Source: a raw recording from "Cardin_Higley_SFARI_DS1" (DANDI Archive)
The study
MeCP2 regulates gene expression; its loss causes Rett syndrome and its excess MECP2 duplication syndrome. The authors used widefield calcium imaging in awake, head-fixed mice to compare large-scale neocortical activity in control, MeCP2 knock-down and MeCP2 overexpression animals.

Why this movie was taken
It is one of many recordings in that comparison, from a male control mouse (104), and was not chosen for its content. Dorsal neocortex, both hemispheres, is seen from above; the view may be rotated or mirrored. GCaMP (470 nm excitation) brightens with pooled neural activity; each pixel pools many cells. Left: fluorescence. Right: dF/F against each pixel's clip mean, -2.9% (black) to +4.7% (white). The authors corrected for blood flow, but midline and rear-vein changes are likely residual blood signal; mottling is noise. No stimulus is listed. Wheel speed (2 s means) is high at about 0-4, 8-12, 22-26 and 38-42 s, and near zero from 42 s; face movement is also higher in these periods. The clip runs 0-59.7 s in 200 frames, 0.3 s apart, each averaging three 10 Hz frames. Every 4th image line was used and enlarged by interpolation; the right panel is smoothed. No motion or bleaching correction was added. Spatial scale is not recorded.

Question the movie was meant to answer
How does cortical fluorescence vary over time and across regions in a control mouse, and does it relate to running or face movement?

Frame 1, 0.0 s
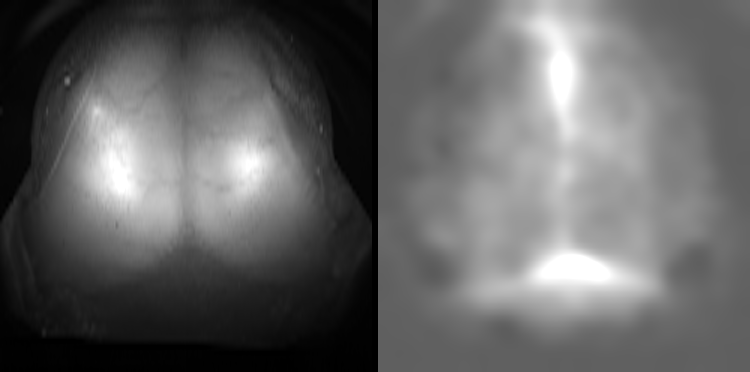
The two hemispheres of dorsal neocortex are exposed here in an awake control mouse, with frontal and motor areas probably toward the end away from the broad rear vein, and somatosensory, retrosplenial and visual areas behind them. When neurons fire, calcium enters and binds GCaMP, so each point sums the spiking and synaptic input of many cell bodies and processes. Thalamic input, long-range and callosal connections tie areas together, and in other mouse studies running and whisking bring acetylcholine and noradrenaline release that shifts the whole cortex into an aroused state. The recording asks how activity in a brain with normal MeCP2 follows such spontaneous behaviour.

The mouse is running now, and most of both hemispheres sits modestly above its clip average, roughly 1–2%, with only weak patchiness and no area clearly leading. That fits broad, bilateral arousal-related activation, though one frame cannot separate it from early-clip bleaching or residual blood signal. The strongest signal follows the midline and rear venous sinuses, so it probably reflects blood volume or flow rather than neurons. The paired bright patches in raw fluorescence mark resting brightness, set by GCaMP expression and illumination, and do not themselves show greater activity.

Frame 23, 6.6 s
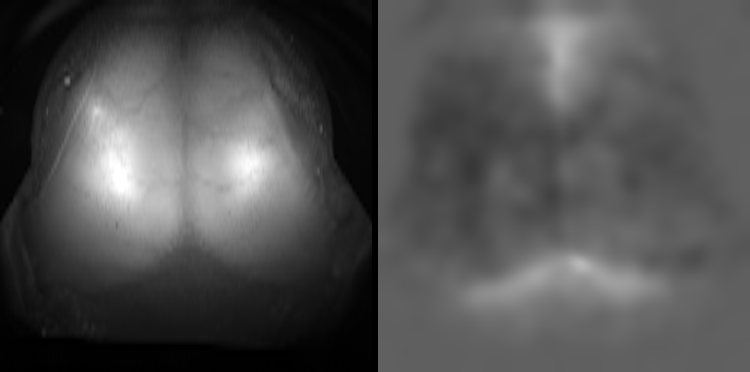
The cortex leaves its active state in two steps around the end of the running bout. Activity is not steady during the run: both hemispheres sag by 1.2 s while staying above their clip mean, then recover to a broad peak near 2.7–3.0 s that includes the posterior and lateral areas. This rebound argues against steady bleaching as the main explanation for the high start. Most of the rise is gone by 4.5 s, consistent with reduced firing and calcium clearance as movement-related drive wanes.

The decline is uneven. At 4.2 s paired central-anterior areas rise again to about 2–3% while the rest of cortex falls, and roughly mirror-image foci stay about 1% above posterior cortex through 5.4 s, perhaps limb sensorimotor cortex handling the last steps or posture and coupled through the callosum.

At 5.7 s, with the wheel slow or stopped, the whole cortex rebounds for about half a second, posterior areas to above 2%, as a brief arousal pulse or small movement might cause. From this rebound the central-anterior areas fall earlier than posterior cortex, and by 6.6 s most areas lie slightly below their clip mean, more so in one hemisphere. The sinuses rise and fall alongside, so residual blood signal may contribute to the broad component.

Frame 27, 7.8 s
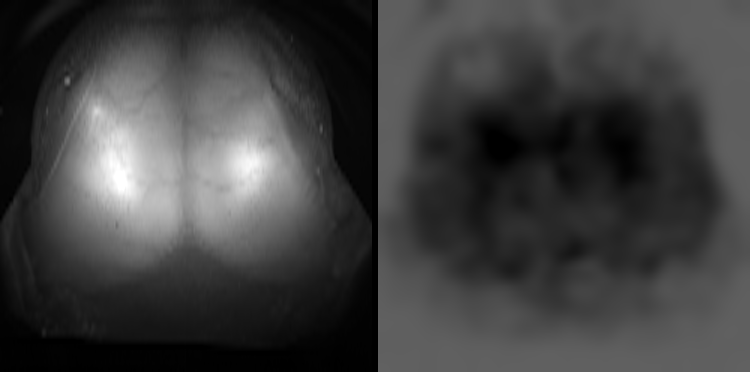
The cortex falls into a deep, bilateral low in the pause between running bouts. The fall builds steadily over about 1.2 s, with near mirror-image foci in the central-anterior cortex of both hemispheres leading and ending deepest, close to 3% below their clip mean. Posterior and lateral areas follow to a shallower low, while parts of frontal cortex stay nearer their mean.

Falling spiking and synaptic input, with calcium leaving the cells and GCaMP releasing it, would produce this gradual decline. The matched foci suggest a shared loss of drive through thalamic, callosal or neuromodulatory input. They lie in roughly the region that stood out as the run ended, at 4.2–5.4 s, so limb sensorimotor cortex may be the part that swings most between running and stillness, though its identity is a guess.

The midline and rear sinuses also drop, ending only about 1–1.5% below their means. Blood signal could explain some of the broad decline, but less easily the paired foci, which end deeper. The low need not mean silence, only less activity than the clip average.

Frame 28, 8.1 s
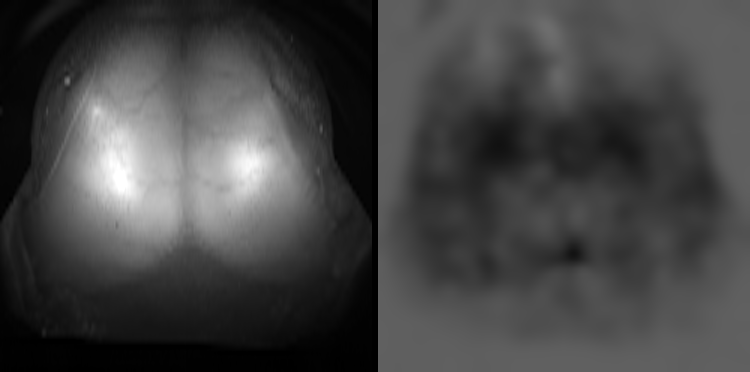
The cortex starts to climb out of its low at about the time the next running bout begins. The gain is small, about 0.5%, and uneven: medial frontal cortex in one hemisphere returns to about its clip mean or just above it, and medial posterior areas, probably retrosplenial and neighbouring visual cortex, recover to roughly 1% below theirs. The paired central-anterior foci rise too, but remain the lowest areas, and lateral cortex changes less.

Renewed spiking and synaptic input would bring calcium back into many cells at once, as expected if arousal or motor preparation were returning. The frontal patch may be secondary motor cortex, which is active around movement onset in other mouse studies, but it lies near the midline and could include blood signal. Two-second wheel averages cannot show whether cortex or running led.

The rear sinus stays more than 1% low and changes no more than the cortex does, so this frame neither supports nor excludes a shared blood contribution.

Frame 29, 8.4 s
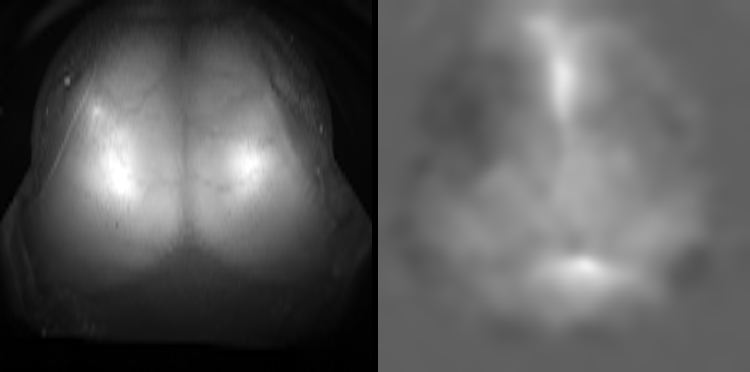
The cortex switches abruptly from its low into a broad bilateral active state, as the second running bout begins or is about to. In 0.3 s, medial posterior cortex, probably retrosplenial and neighbouring visual areas, jumps from about 1% below its clip mean to 1–2% above, and posterolateral patches rise in both hemispheres. The fall took over a second, so entry is faster than this exit. That fits many cells being recruited together by thalamic and arousal-related input, with GCaMP rising faster than it decays.

The central-anterior foci gain as much, about 2.5–3%, but from a deeper low, so they reach only about 0–1% and trail posterior cortex. One hemisphere's anterolateral cortex stays slightly below its mean.

The midline and rear sinuses surge to nearly 4% in the same step, while the brain surface shows no measurable sideways shift. In other mice, haemoglobin in the large draining veins falls early after locomotion starts (PMC11931294); less absorbing blood would brighten the sinus this quickly. Blood signal could therefore inflate the rise near the midline.

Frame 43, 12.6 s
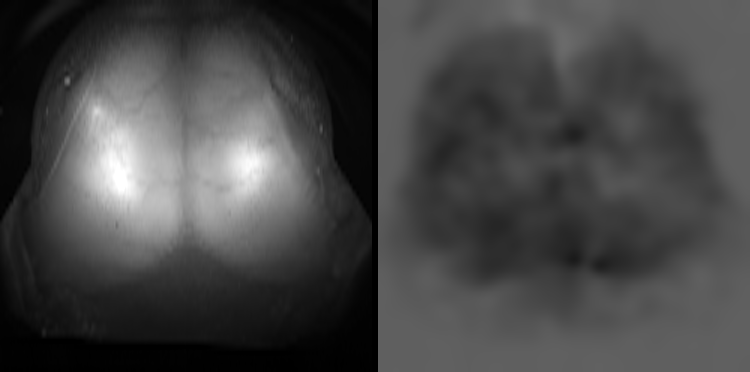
The cortex sustains its active state through the second run, then drops out of it around the bout's end. Both hemispheres peak near 9.0 s, with posterior and medial areas about 2% above their clip mean and the central-anterior foci now recruited to the same level, and settle to about 1% through 11.1 s. A strong onset followed by a lower plateau would fit an arousal surge that partly adapts while running continues.

Just before the run ends, the paired central-anterior areas surge alone, to about 3% on both sides at 11.7 s, while posterior cortex is already falling. At 12.0 s they are still about 1% above their mean with their neighbours slightly below. A similar late rise came at 4.2 s, which strengthens the idea that these areas, perhaps limb sensorimotor cortex, are driven by the final steps, braking or posture. By 12.6 s they too have dropped, and nearly all cortex, frontal areas included, lies about 1% or more low.

The sinuses stay past 4% while cortex eases to its plateau, and fall at 11.7 s as the paired areas peak, so venous signal does not produce that late surge, though it may contribute to the broad decline that follows.

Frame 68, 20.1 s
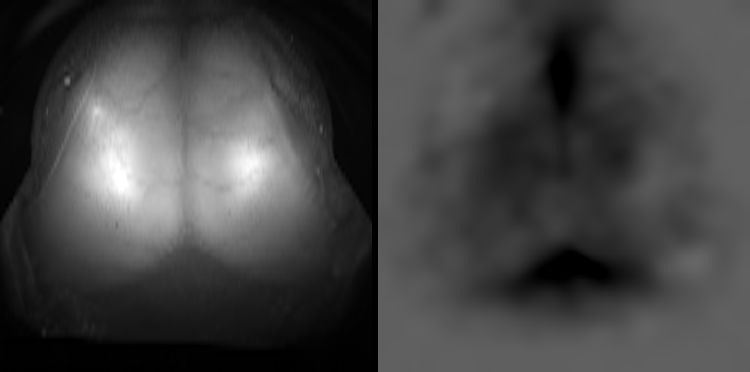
The cortex spends the pause after the second run mostly in a low-activity state, but broad activity returns briefly more than once. The paired central-anterior areas reach almost 3% below their clip mean at 13.2–13.5 s, with posterior cortex more than 2% low. At 15.3–15.6 s nearly all cortex rises to about its mean for about half a second, then sinks again to a second trough at 16.5–17.1 s, when frontal cortex is about 1.5% low as well. Another partial recovery follows at 18.0–18.3 s.

The possible limb sensorimotor areas are among the lowest in each trough, as at 7.8 s, so they seem to swing most between running and stillness. The upswings recruit distant areas together, probably through changing arousal or small movements in quiet wakefulness, although no single movement is resolved here. By 18.9–20.1 s lateral cortex is within 1% of its mean and a posterolateral patch slightly above it, while the central areas remain 1–2% low.

The sinuses track the cortex only partly. The anterior midline is just over 1% low in the first trough, both sinuses are near −2.9% at 15.0 s as cortex recovers, and both are deep again in the second trough. Venous signal therefore does not simply produce the lows, but may deepen them.

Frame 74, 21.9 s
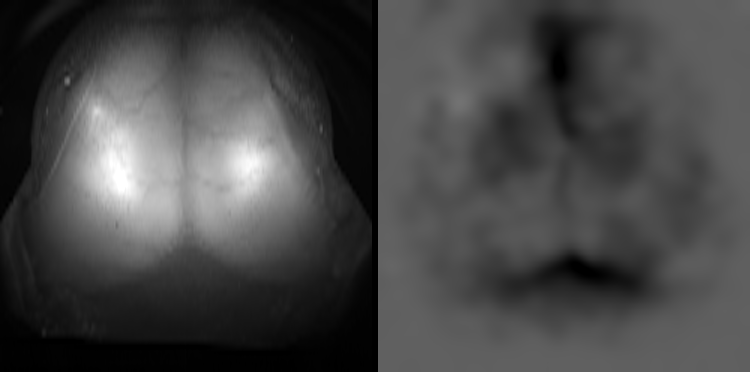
The cortex stays in its quiet state up to the edge of the third run, but the low becomes more localized. Activity first dips slightly across frontal and lateral areas at 20.4–20.7 s, then most areas recover within about half a second. By 21.9 s medial posterior cortex, probably retrosplenial and nearby visual areas, is close to its clip mean, while the paired central-anterior areas remain roughly 1% below theirs. The broad input these regions share may be recovering while drive to the possible limb sensorimotor areas stays weak, as expected if the limbs are still quiet.

One hemisphere's anterolateral cortex rises to about 0.5% above its mean from 21.3 s. It could be whisker or face sensorimotor cortex responding to small facial movements, but the rise is weak and its counterpart is fainter. There is no abrupt bilateral surge like that at 8.4 s.

The sinuses stay strongly low through 21.6 s while posterior cortex recovers, so venous signal alone does not explain this change; they begin to ease only at 21.9 s.

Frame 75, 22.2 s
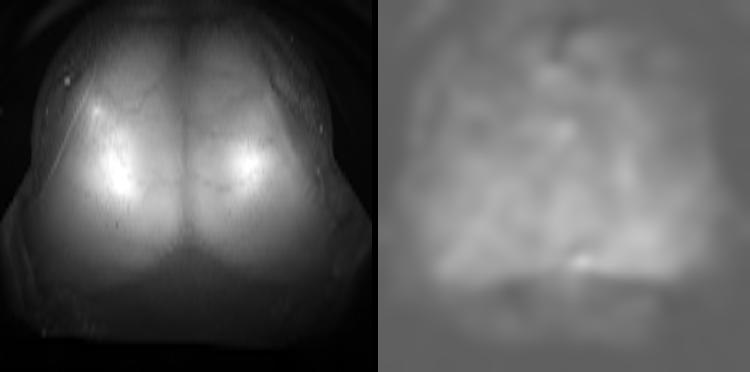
The cortex switches into its broad active state within 0.3 s, as the third run begins or is about to. Posterior and posterolateral areas, probably visual and retrosplenial cortex, jump from 0.5–1% below their clip mean to about 2–3% above it in both hemispheres, while frontal and anterolateral cortex rises less, to roughly 1%. The paired central-anterior areas go from more than 1% low to about 1.5% high. As at 8.4 s, the possible limb sensorimotor areas gain about as much as the rest but sit below posterior cortex at onset. A second sudden, bilateral onset supports a shared trigger, such as thalamic drive with arousal-related neuromodulation, though the order of running and cortex stays unresolved.

The sinuses lose their deep low in the same instant, and a bright spot abuts a darker band at the rear vein. The cortical surface shows no measurable sideways shift, so a vascular change as running starts is the likelier source. It may inflate part of this step near the midline, but the posterolateral rise lies well away from the sinuses.

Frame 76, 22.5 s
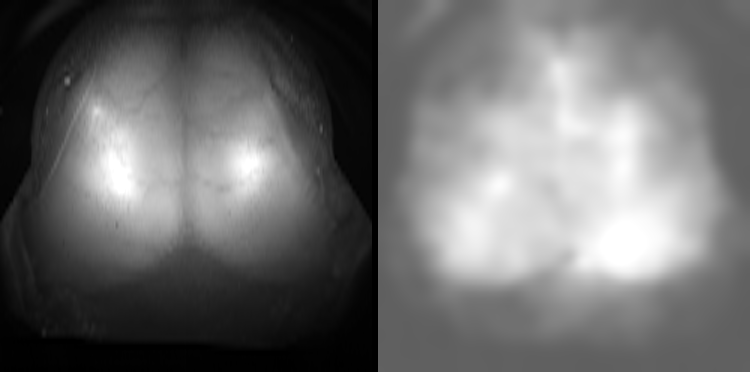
The cortex's activation keeps growing into the strongest bilateral surge so far, as the third run starts or gets under way. Central and medial areas of both hemispheres roughly double to 3–4% above their clip mean, about twice the 9.0 s peak. Posterior cortex, probably visual, leads: one hemisphere reaches or exceeds the 4.7% display limit, while its counterpart rises to about 4%. Frontal and anterolateral areas remain lower, mostly 1–2%.

Continued recruitment of neurons and accumulating calcium would explain a rise extending over two frames. In other mice, voltage imaging shows arousal depolarizing primary visual cortex first and hyperpolarizing it afterwards, while barrel cortex is only hyperpolarized (PMC5883328). An early depolarization of that kind could favour posterior areas here, though the broad rise needs a wider drive as well. The possible limb sensorimotor areas also rise, as a strong elongated patch in one hemisphere and a smaller focus in the other. The asymmetry may reflect unequal movement or input.

The bright rear-vein spot disappears as posterior cortex surges, so venous signal alone is an unlikely cause, although the anterior midline brightens and remains suspect.

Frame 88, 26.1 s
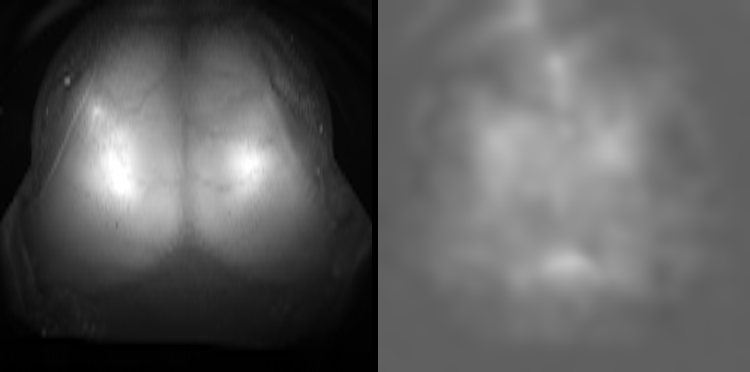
The cortex shifts from a brief posterior surge to activation dominated by the possible limb sensorimotor areas, then steps down near the end of the third run. Posterior, probably visual, cortex loses its lead within 0.3–0.6 s, easing to about 3–3.5% above its clip mean. The paired central-anterior areas climb to the 4.7% limit on both sides by 23.4 s, their strongest activation so far, then ease to about 3.5% by 24.6–24.9 s. An onset-linked arousal input that fades while stepping keeps driving limb areas would fit this handover.

The active state weakens between 24.9 and 25.5 s, yet these paired areas still stand out, one rebounding to almost 4% as the rest falls. By 26.1 s they retain a little over 2%, while lateral cortex is only about 0.5% above its mean. As at 4.2 and 11.7 s, they hold or rise late while neighbouring areas decline, strengthening their link to movement.

The anterior midline reaches the display limit at 22.8 s and the rear sinus only at 23.7 s, after the posterior peak. They decline from 25.5 s alongside cortex, so incomplete blood correction may exaggerate the broad fall, but less easily explains the paired areas.

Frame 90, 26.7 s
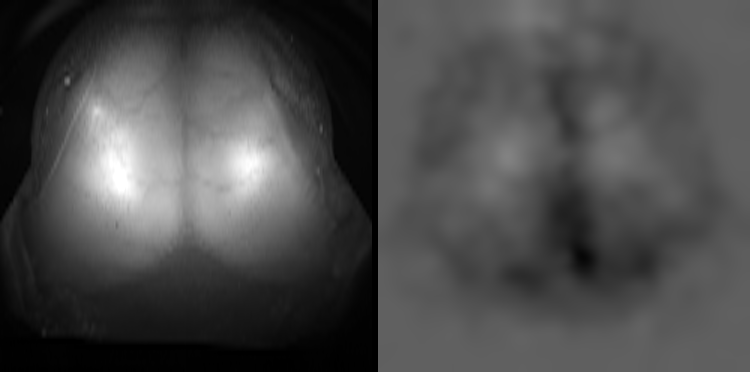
The cortex completes its exit from the third run's active state in two steps, with the possible limb sensorimotor areas switching off last. By 26.4 s the surrounding cortex sits near its clip mean, while the paired central-anterior areas hold at about 2%, leaving two compact, nearly mirror-image patches. By 26.7 s they too have fallen, to about 0.5–1% above their mean, while lateral and posterior cortex lies up to about 1% below.

The broad arousal-related drive probably collapses first, while limb areas stay engaged by final steps or postural adjustment, linked through the callosum or shared thalamic input. GCaMP's slow decay could prolong their signal, but should do so elsewhere too.

The rear sinus goes from about 2% high at 26.1 s to about 1.5% low at 26.7 s, with no measurable sideways shift of the brain, so its blood content or oxygenation probably changes quickly as running stops. The deepening midline low makes the neighbouring retrosplenial decline uncertain, but cannot easily explain the persisting pair.

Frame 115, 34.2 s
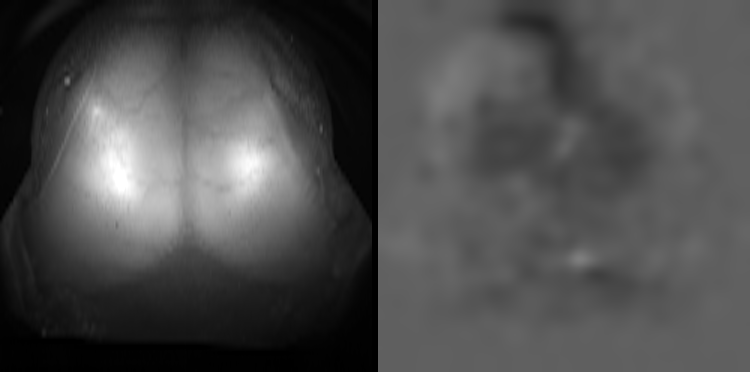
The cortex sinks into its longest broad low after the strongest run, then returns toward baseline in abrupt steps while the mouse is not running. By 27.9 s the possible limb sensorimotor areas have lost their post-run advantage and lie, with posterior cortex, more than 1% below their clip mean, while frontal cortex stays nearer its own. At 29.1–30.6 s nearly all cortex is low, by about 2% centrally and posteriorly, probably reflecting withdrawal of shared arousal and movement-related drive.

Within 0.6 s cortex then jumps by almost 2%: at 31.2 s posterior and posterolateral areas are 0.5–1% above their mean, more in one hemisphere, with frontal cortex still low. The rise is lost by 31.8 s. A second pulse at 33.6 s takes nearly all cortex to about 0.5–1% and is gone a frame later. Such brief, shared recruitment without running would fit twitches or short arousal pulses; in other resting mice, whisker twitches under 0.5 s are frequent (PMC10238096).

By 34.2 s most cortex is near its mean, but the paired areas remain almost 1% low and one hemisphere's anterolateral cortex is slightly high. The sinuses fall past −2.9% in the low. They are still dark at 31.2 s but flash bright at 33.6 s, so blood signal is a likelier contributor to the second pulse than to the first.

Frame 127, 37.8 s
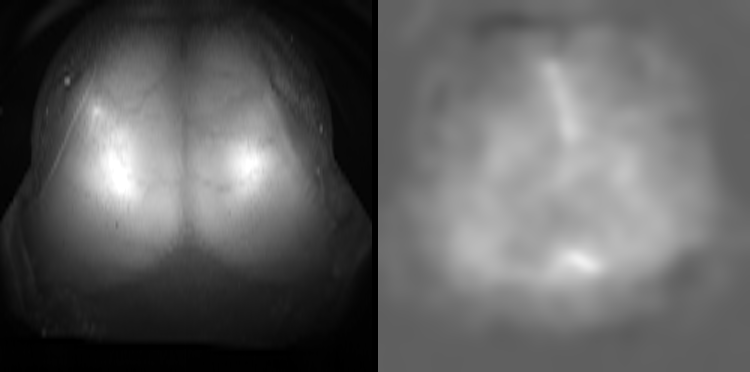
The cortex re-enters its broad active state at about the time the fourth run begins, after one more sag during quiet. Its recovery did not hold: by 36.0–36.3 s nearly all cortex had sunk to roughly 1–2% below its clip mean, probably as shared input fluctuated. By 37.2 s most areas were back near their means, with the paired possible limb sensorimotor areas still about 1% low.

The onset begins unequally at 37.5 s. One hemisphere's central and posterolateral cortex leaps to almost 2%, with posterior cortex of the other close behind, while that hemisphere's limb area reaches only about 0.5% and frontal cortex stays near its mean. By 37.8 s the two sides match: posterior, probably visual, areas reach about 2.4%, the paired areas about 2%, and frontal and anterolateral cortex lags near 1%. A third posterior-led onset strengthens the idea of a common arousal or thalamic trigger tied to running, which recruits the hemispheres up to a frame apart. Which came first, cortex or running, is still unresolved.

The sinuses pass −2.9% during the sag but stay slightly below their means at 37.5 s, when cortex has already risen, and brighten to 2–4% only at 37.8 s. Blood signal therefore does not start this activation, though it may inflate the second step near the midline.

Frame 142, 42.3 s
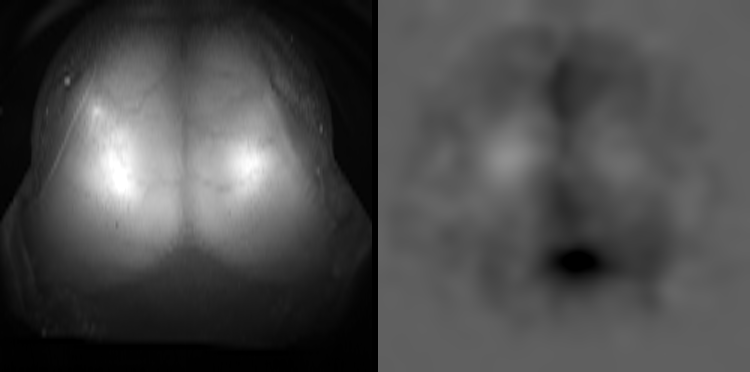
The cortex carries the fourth run in two waves, then drops out of its active state as the run ends. The first wave is broad, taking central and posterior areas to about 3% above their clip mean by 39.3 s and lateral areas to almost 2%, as shared arousal-related drive would; it ebbs to about 1.5–2% centrally by 40.2 s. The second builds from 40.5 s in the paired central-anterior areas, which reach the 4.7% limit on both sides at 41.4 s, close to their peak in the third run, as surrounding cortex rises less. Perhaps limb sensorimotor cortex is responding to vigorous final steps or braking, synchronized by callosal or common thalamic input.

By 42.3 s medial and posterior cortex lies about 1% low, yet one paired area keeps almost 1% and its partner stays near its mean. Near the end of all four runs these areas have risen or held while their neighbours fell, strengthening the movement link.

The rear sinus is near the display limit in the first wave and again at 41.4–41.7 s, so blood signal may inflate both peaks. It dims at 41.1 s, however, while the paired areas are already climbing. Its plunge to about −2.9% makes the nearby decline less certain.

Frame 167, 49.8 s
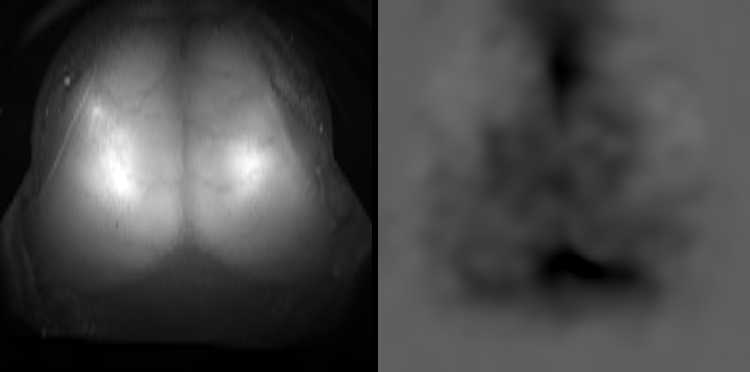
The cortex settles into the quiet state after its last run, and its paired, possibly limb sensorimotor areas lose the activity they had kept. By 43.5 s they have joined a broad bilateral low of about 1–2% below the clip mean, probably as postural drive ended and shared arousal input was withdrawn. Activity lifts slightly at 43.8 s, then reaches a trough near 2% at 44.7 s. The sinuses are only about 1% low in the first sag but beyond −2.9% in the second, so a vascular response may deepen the second, especially in posterior cortex.

The cortex recovers only partly by 46.2–47.4 s. At 47.7 s nearly all areas then rise together within 0.3 s, to between their mean and almost 1% above, and the rise is mostly gone by 48.3 s. With the wheel nearly still, this looks like a brief arousal pulse or twitch, but the rear sinus brightens to about 2% with it, so part may be blood signal.

After another sag at 48.6 s the cortex divides: anterolateral areas on both sides return to about their mean by 49.5–49.8 s while central areas stay about 1% low. The anterolateral recovery could be whisker or face cortex, as suggested at 21.9 s, while limb drive stays weak.

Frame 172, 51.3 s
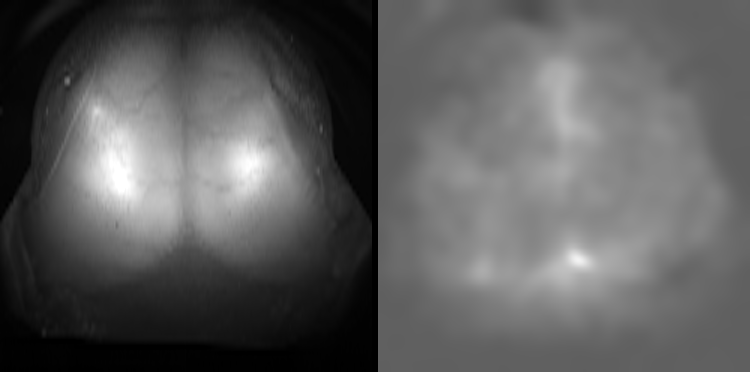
The cortex activates broadly without a running bout, and this time the rise starts locally. A lateral patch in one hemisphere, behind the possible limb areas, emerges at 50.4 s and reaches roughly 1% above its clip mean by 50.7 s, while central-anterior and frontal cortex stays low. It could be whisker sensorimotor (barrel) cortex driven by a twitch or touch: face movement averaged over 50–52 s is more than double that of the two seconds before, though its exact moment is not resolved, and the patch's counterpart is faint. By 51.0 s posterior cortex has risen on both sides, and by 51.3 s nearly all of both hemispheres sits about 1% high, as if local input were followed by a shared thalamic or arousal-related shift.

The paired central areas join late and do not stand out, as expected if the limbs are not stepping. Broad activation therefore does not require running, which loosens the link proposed at 37.8 s; face movement or arousal may be enough. The sinuses are still dark when the patch appears, so venous signal hardly explains it; their bright surge at 51.3 s may inflate the final step.

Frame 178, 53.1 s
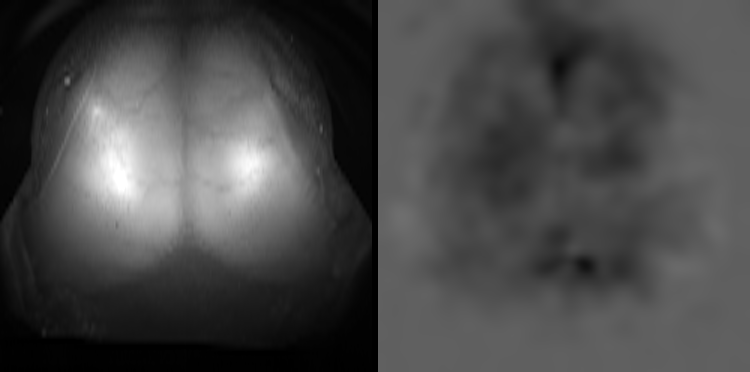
The cortex's activation without running is brief: it peaks and drops back into a low within about 2 s, and this time the possible limb sensorimotor areas leave first. At 51.6 s posterior and posterolateral, probably visual, cortex on both sides reaches about 1–2% above its clip mean, then most areas fall close to their means by 51.9–52.2 s. One hemisphere's anterolateral cortex rises again alone, to about 1% at 52.5 s, perhaps with a face movement. By 52.8 s the paired central-anterior areas slip below their mean, while that lateral cortex and a medial posterior patch, perhaps retrosplenial, stay near or slightly above theirs. By 53.1 s most cortex is low and the pair about 1.5% low.

Near the end of all four runs these areas held or rose while their neighbours fell, so their early exit here, like that after the 5.7 s rebound, supports a link to limb movement rather than slower GCaMP decay. A short arousal pulse without stepping would fit. The rear sinus is already below its mean at 51.9 s while cortex is not yet low, so venous signal poorly explains the paired fall, though it may deepen the final broad drop.

